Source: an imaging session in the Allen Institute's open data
# Resting cells in motor cortex return as a winning streak ends

For just over four minutes, a mouse earned water on every attempt at a task controlled by one neuron in its motor cortex. Throughout that run, a group of cells that had been busy while the animal rested was almost silent. On the twenty-third trial the water did not come. About four seconds into that trial, well before it was lost, the resting cells switched back on. They stayed in play for the remaining twelve minutes, even after the mouse stopped missing.

In this one session, the upper layers of motor cortex carried much more than the signal that won the reward. Two other cells joined the winning burst. Others marked the start of the trial, the wait and the drink. Several seemed to remember how the last trial had ended, but more probably followed the position of the water spout, where less than a millimetre decided which cells responded.

## The circuit and the task

Layer 2/3 of primary motor cortex is a network of interconnected excitatory neurons. It combines sensory and thalamic input and drives the deeper cells that carry motor commands. A brain-computer interface gives one of these neurons a consequence of its own. Here the activity of a single "conditioned neuron", whenever it passed a threshold, stepped a water spout towards the mouse. Each trial began with the spout withdrawing and a tone sounding. The mouse then had ten seconds to bring the spout 6 mm closer, in nine steps, and could lick it for water.

Using this task, Daie and colleagues (bioRxiv, 2026; PMC12991118) found that mice typically improve within tens of trials. The conditioned neuron changes more than most of its neighbours, and local connections change most among cells that are active before the trial starts.

This session followed 27 hand-picked cells, 125 micrometres deep, in an eight-month-old male whose excitatory neurons made the calcium indicator GCaMP6s. The mouse sat head-fixed in a tube, so there was no running. Five usable minutes of rest preceded 78 trials lasting 16 minutes. Its previous training is not documented. Unusually, a pulse of blue light lasting one to four seconds followed every trial and hid the cells meanwhile. It is logged as photostimulation, but its target is not recorded.

Below, a cell counts as "active" when its fluorescence stands clearly above its own baseline noise. Response sizes are in standard deviations (SD) of that cell's activity during the task.

## An early gain, a slump and a recovery

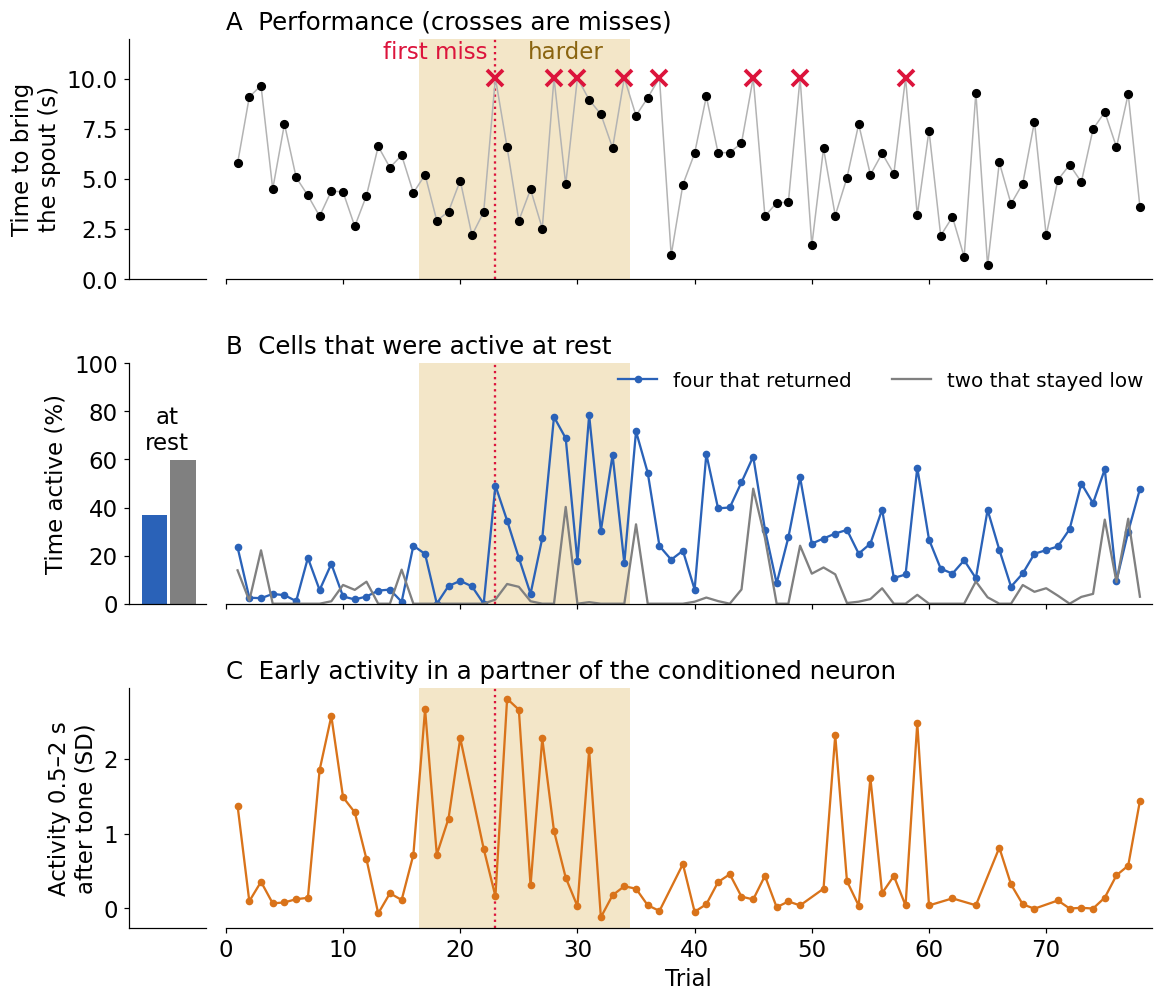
*Performance (A), the cells that were active at rest (B), and early-trial activity in one partner of the conditioned neuron (C). Shading marks the trials with the highest threshold.*

The conditioned neuron worked in bursts. It produced six in the five minutes of rest and 66 in the twelve usable minutes of the task, nearly a fivefold rise in rate, or threefold if smaller bursts are counted. A burst accompanied 61 of the 70 rewards, and the spout typically arrived 0.6 seconds after the burst began. Bursts were only loosely tied to the tone, following it by a median of 4.3 seconds, with the middle half spread between 2.7 and 6.2 seconds. The remaining rewards came without a clear burst, because small fluctuations and noise also nudged the spout along. At the starting threshold they gave about one step a second, roughly enough to win unaided.

At first the neuron seemed to be learning quickly. The median time to bring the spout fell from 7.7 seconds in the first five trials to 3.4 seconds in trials 17 to 22. The neuron's activity in the five seconds after the tone grew fourfold, from 0.25 to 1.0 SD. This fast run came just after the threshold was raised, at trial 17, to nearly twice its original height above baseline, which removed about three quarters of the free steps.

Then came a slump. In trials 28 to 37 the neuron fell back to 0.25 SD and the mouse missed four times in ten. The threshold was eased from trial 35, though it ended above its starting level. The last 20 trials all succeeded, with the neuron at 0.6 SD, and trials 61 to 66 were as quick as the early run. But the median of those 20, 4.9 seconds, was no better than the 4.8 seconds of the first 16. Across the session there was no trend in speed (rank correlation 0.01), even allowing for the changes of threshold.

The task therefore recruited this neuron, but the session does not show the sustained improvement seen on average in published work. Speed that comes and goes within minutes looks more like shifting strategy or engagement than a lasting change in synapses, although activity alone cannot settle that.

## Resting cells fall silent, then return around the first miss

Starting the task changed which cells were working. Ten of the 27 were active for less than 2.5% of rest but for 11 to 30% of the task. Six others went the opposite way, from 44% of the time at rest to 6% during the first 22 trials.

Four of those six came back. They were active for 37% of rest, 7% of the first 22 trials, 44% of trials 23 to 45, and 28% thereafter. For three of them, the best single dividing point in the session was trial 23, the first miss. For the fourth it was trial 27. The switch was not clean: two had burst strongly on trial 16, a success, and the group fell quiet again on trial 26. The other two resting cells stayed low, at about 8% against 60% at rest, so the cortex did not simply revert to its resting state.

The cells did not wait for trial 23 to time out. The largest responder began to rise 3.3 seconds after the tone, and three of the four were strongly active by 4.4 seconds. That is roughly when the spout had lately been arriving, but 12 of the 22 earlier trials had also run longer than this. From then on, the group quietened with reward: its active time fell from 37% just before the water to 7% two seconds after. Around the start of the next trial, it was more than twice as high after a miss as after a reward (1.6 against 0.6 SD).

Several simple explanations fail. Longer trials do not account for the return, because in the same window, two to four seconds after the tone, the cells were active 8% of the time before the first miss and 45% in trials 23 to 45. The higher threshold had no immediate effect, since they stayed at 8% through the first six harder trials. Allowing for measured brain movement left the step essentially unchanged. Steadily growing satiety fits poorly with activity that jumped and then partly receded.

Nor were these cells an error signal in any strict sense. They stayed active through the last 20 trials, all of them successes. They had almost no relation to the conditioned neuron (correlations from −0.03 to 0.15), and after their return they did not reliably distinguish slow trials from fast ones.

My guess is that they follow a state, such as a posture, fidgeting or a loosening of engagement, that uninterrupted success had kept away. In deeper motor cortex, the change from quiet waking to movement is known to suppress some neurons and excite others, the latter through noradrenaline (Cell Reports, 2015; PMC4451462). Something similar could sort these superficial cells. But a session has only one first miss, and the coincidence cannot show whether a stalling trial caused the change, the change caused the miss, or neither.

## The trial passes from one set of cells to the next

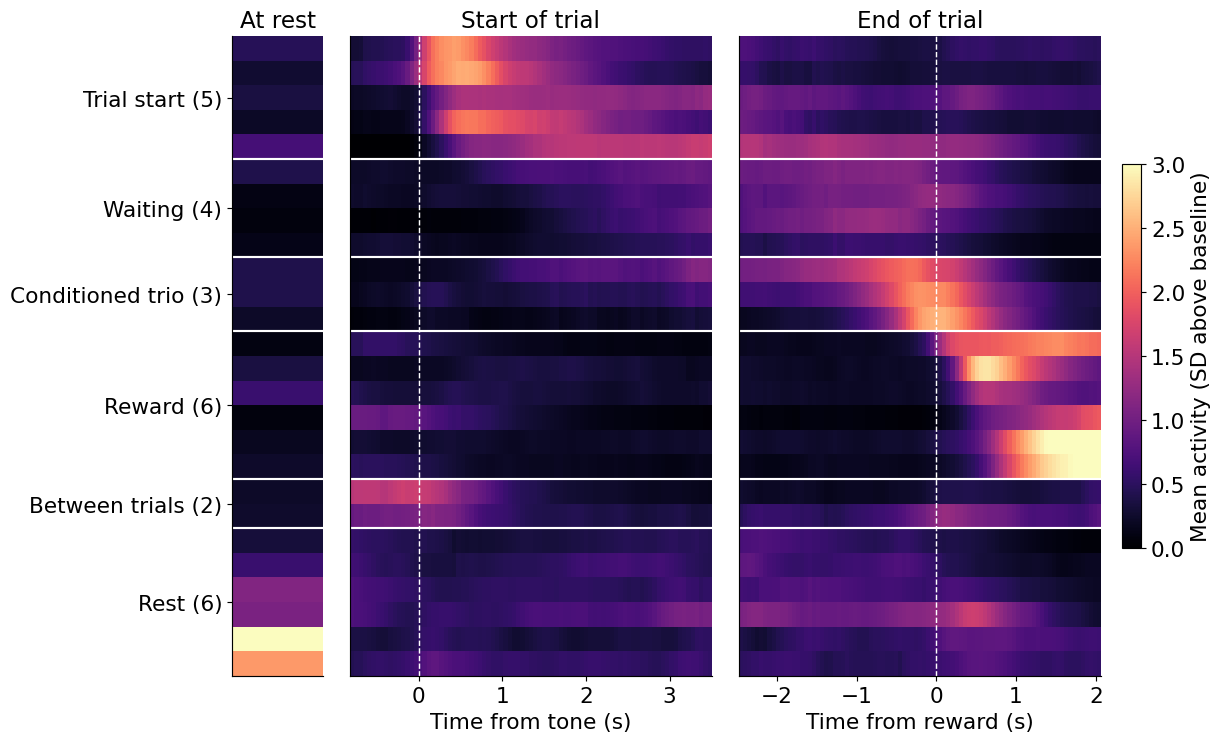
*Each row is one cell, grouped by when it was active. The middle panel shows trials that followed a reward. One nearly silent cell is omitted.*

Five cells opened the trial. Two had already reached half their peak when the tone sounded, and the others did so about 0.2 to 0.4 seconds later. Four more cells built up slowly during the wait. The conditioned neuron and two partners then burst just before the spout arrived.

Six cells took over at reward. One reached half its peak as the tongue made contact, two about 0.3 seconds later and three at 0.8 to 0.9 seconds, in the same three waves on odd and even trials. The second wave was brief, whereas the last stayed high or kept climbing until the blue light hid it. Two further cells were most prominent between trials.

The reward end of this relay was the most dependable. The times of tone and reward predicted 83% and 71% of the variance of the two latest reward cells in held-out trials. The figure was 14% for the median cell and under 10% for every resting cell.

The spacing probably reflects successive sensations and actions: the spout leaving, the wait, the tongue reaching out and sustained drinking. It need not be a chain in which each cell excites the next. The spout's arrival, licking and water nearly always came together, so "reward cell" describes only when a cell was active.

## The conditioned neuron bursts as one of three

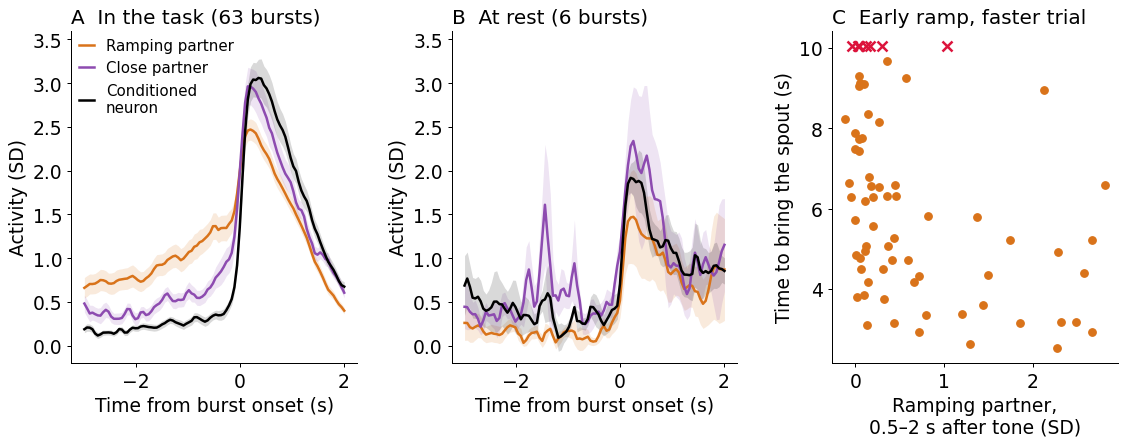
*The conditioned neuron and its two partners around its bursts in the task (A) and at rest (B). Early activity in the ramping partner foretold a quicker trial (C; crosses are misses). Bands show standard errors.*

Only one neuron was connected to the spout, but two others rose with it in 59 and 57 of its 63 bursts during trials. Their correlations with it were 0.68 and 0.45, and no other cell exceeded 0.22. With the average responses to tone and reward set aside, the two correlations were still 0.53 and 0.34, while the typical pair of cells stood at zero.

The partners reached half height about 0.1 second before the conditioned neuron. That is only one or two imaging frames, too little to establish who drives whom, but it argues against their merely sensing the steps that the burst produced. Nor were they copies of its signal: their frame-to-frame noise was nearly independent of it, and each sometimes fired without it.

The grouping seems to predate the day's training. At rest, the same two cells were already the conditioned neuron's best matches, with correlations of 0.31 and 0.19, and each joined most of its six bursts. With so few bursts the evidence is modest: the stronger correlation only just beat the best match expected by chance. Across all pairs, correlations at rest also resembled the shared fluctuations during the task (correlation 0.37).

The likely mechanism is that the mouse called on an existing assembly, bound by shared input or mutual connections, more often. Rewarding one member would then reinforce an event that belongs to all three.

## One partner foretells how long the trial will take

The more loosely coupled partner had a second mode of activity. During trials it often ramped up for seconds while the conditioned neuron stayed quiet. Shortly before a burst it already stood at 1.2 SD, against 0.1 SD before bursts at rest.

Its activity 0.5 to 2 seconds after the tone predicted the rest of the trial. Among the 71 trials that outlasted 2.5 seconds, the third with the strongest early activity took a median of 4.3 seconds and the third with the weakest took 7.6 seconds (rank correlation −0.48). The relation held in both halves of the session. It also survived allowance for trial number, threshold, previous outcome, early spout movement and the conditioned neuron's own early activity.

The early ramp was common before the slump. It exceeded 1 SD in 10 of 19 such trials between trials 8 and 27, but in only 6 of 45 afterwards. The partner's activity around the spout's arrival halved over the session, from 2.4 to 1.2 SD, while the conditioned neuron's held at 1.6 SD.

This cell may report a preparatory input that brings the trio close to bursting. The ramp was not necessary, however, since speed recovered largely without it. Nor was it sufficient: this partner was active for 43% of the time in missed trials, when the conditioned neuron was active for only 2%.

## Three trial-start cells depend on the previous outcome

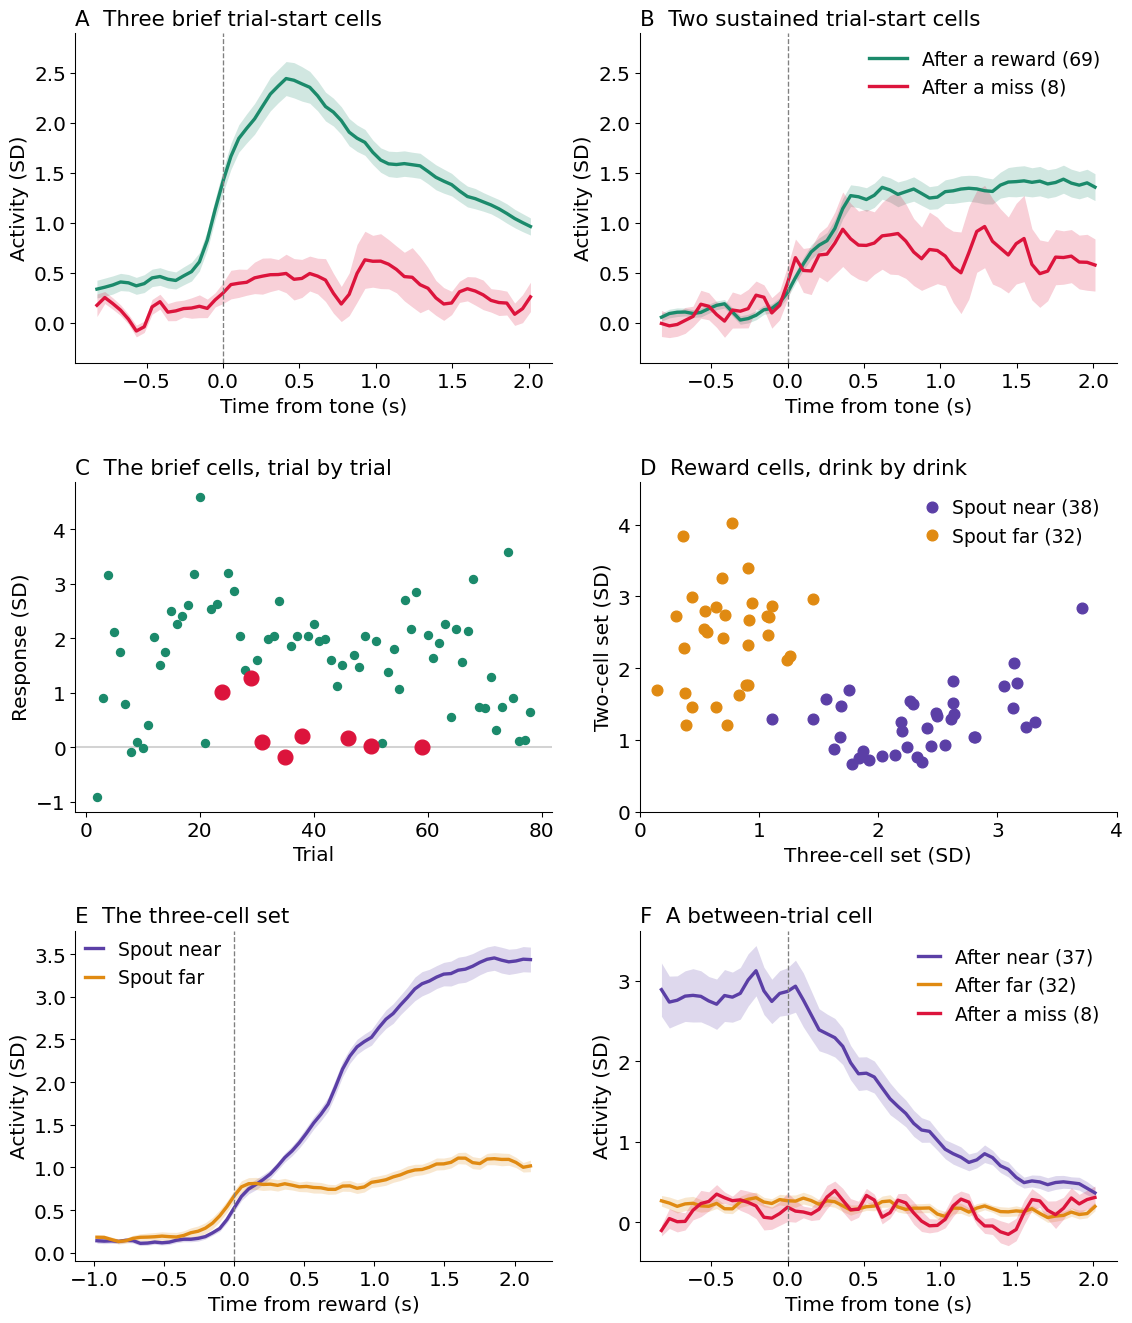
*Trial-start cells after rewarded and missed trials (A to C). Reward cells (D, E) and a between-trial cell (F), according to whether the spout had stopped just within reach ("far") or 0.7 to 0.8 mm closer ("near"). Bands show standard errors.*

The tone was the same on every trial, but the response to the trial's start was not. Three of the five trial-start cells responded briefly, by an average of 1.76 SD after a rewarded trial and only 0.32 SD after a miss, a drop of 82% (p = 0.0001). The response fell after all eight misses and rebounded each time after the next reward. The two cells with sustained responses changed less and not reliably, from 0.94 to 0.71 SD.

The brief cells are therefore unlikely to be simple detectors of the tone. Two began rising before it sounded, just after the spout started to withdraw 0.18 seconds earlier. The simplest explanation is that they register the spout leaving the face, or the animal's reaction to that, since after a miss the spout has less far to go.

Two observations complicate this. One miss left the spout about a single step short, close enough to lick, yet the following response was absent. And some trials after a reward also drew little response, mostly near the beginning and end of the session. Even so, what looks like a memory of success could be held in the position of the spout and the posture of the mouse.

## One extra step of the spout switches the reward pattern

The reward cells did not rise and fall together from one drink to the next. Three formed one set and two formed another, and when one set responded strongly the other responded weakly (rank correlation −0.56). The water valve always opened for the same time, and the mouse nearly always made 13 to 16 licks in the first two seconds. What differed was where the spout stopped. It could keep advancing until the first lick, so on 38 of the 70 rewards it overshot the ninth step and ended 0.7 to 0.8 mm nearer the mouse.

That small distance sorted all 70 drinks into two patterns without overlap (panel D above). With the spout near, the three-cell set responded by 2.4 SD and the two-cell set by 1.3 SD. With it far, they responded by 0.7 and 2.4 SD. Larger bursts of the conditioned neuron overshot more often, but the split remained among bursts of equal size. At a given spout position the trade-off vanished, so the two sets need not inhibit each other.

The spout stayed put until the next trial, and the difference lasted as long. Nearly seven seconds after the reward, one between-trial cell exceeded 1 SD after 29 of 37 near stops, but after only 1 of 32 far stops and none of the misses (panel F). It faded once the spout withdrew.

These cells probably register the spout's touch on the face, or the different movements of tongue and jaw that each position demands. Either way, a single extra step earned by the conditioned neuron seems to have changed what its neighbours did for seconds afterwards, by a route that ran outside the brain.

## What one session leaves open

These cells were chosen by the experimenter and grouped by their responses, so their proportions do not describe the layer as a whole. Their signals include some light from surrounding tissue, and two of the returning resting cells were so alike (correlation 0.82) that they could be parts of one neuron. Measured brain movement explained about 6% of a typical cell's variance and at most 20%. Movements of the face and limbs were not available, and they remain the strongest rival to any account based on expectation.

The blue light is the other unknown. Similar interruptions during the last two minutes of rest, presumably the same pulses, left the resting cells active. But no trial went without a pulse, so an effect on learning or on the slump cannot be excluded.

The clearest next test would be to withhold the spout's movement on a trial chosen at random during a run of successes, while filming the animal. If the resting cells woke at the moment reward was due, and before any change of posture, that would point to a broken expectation.

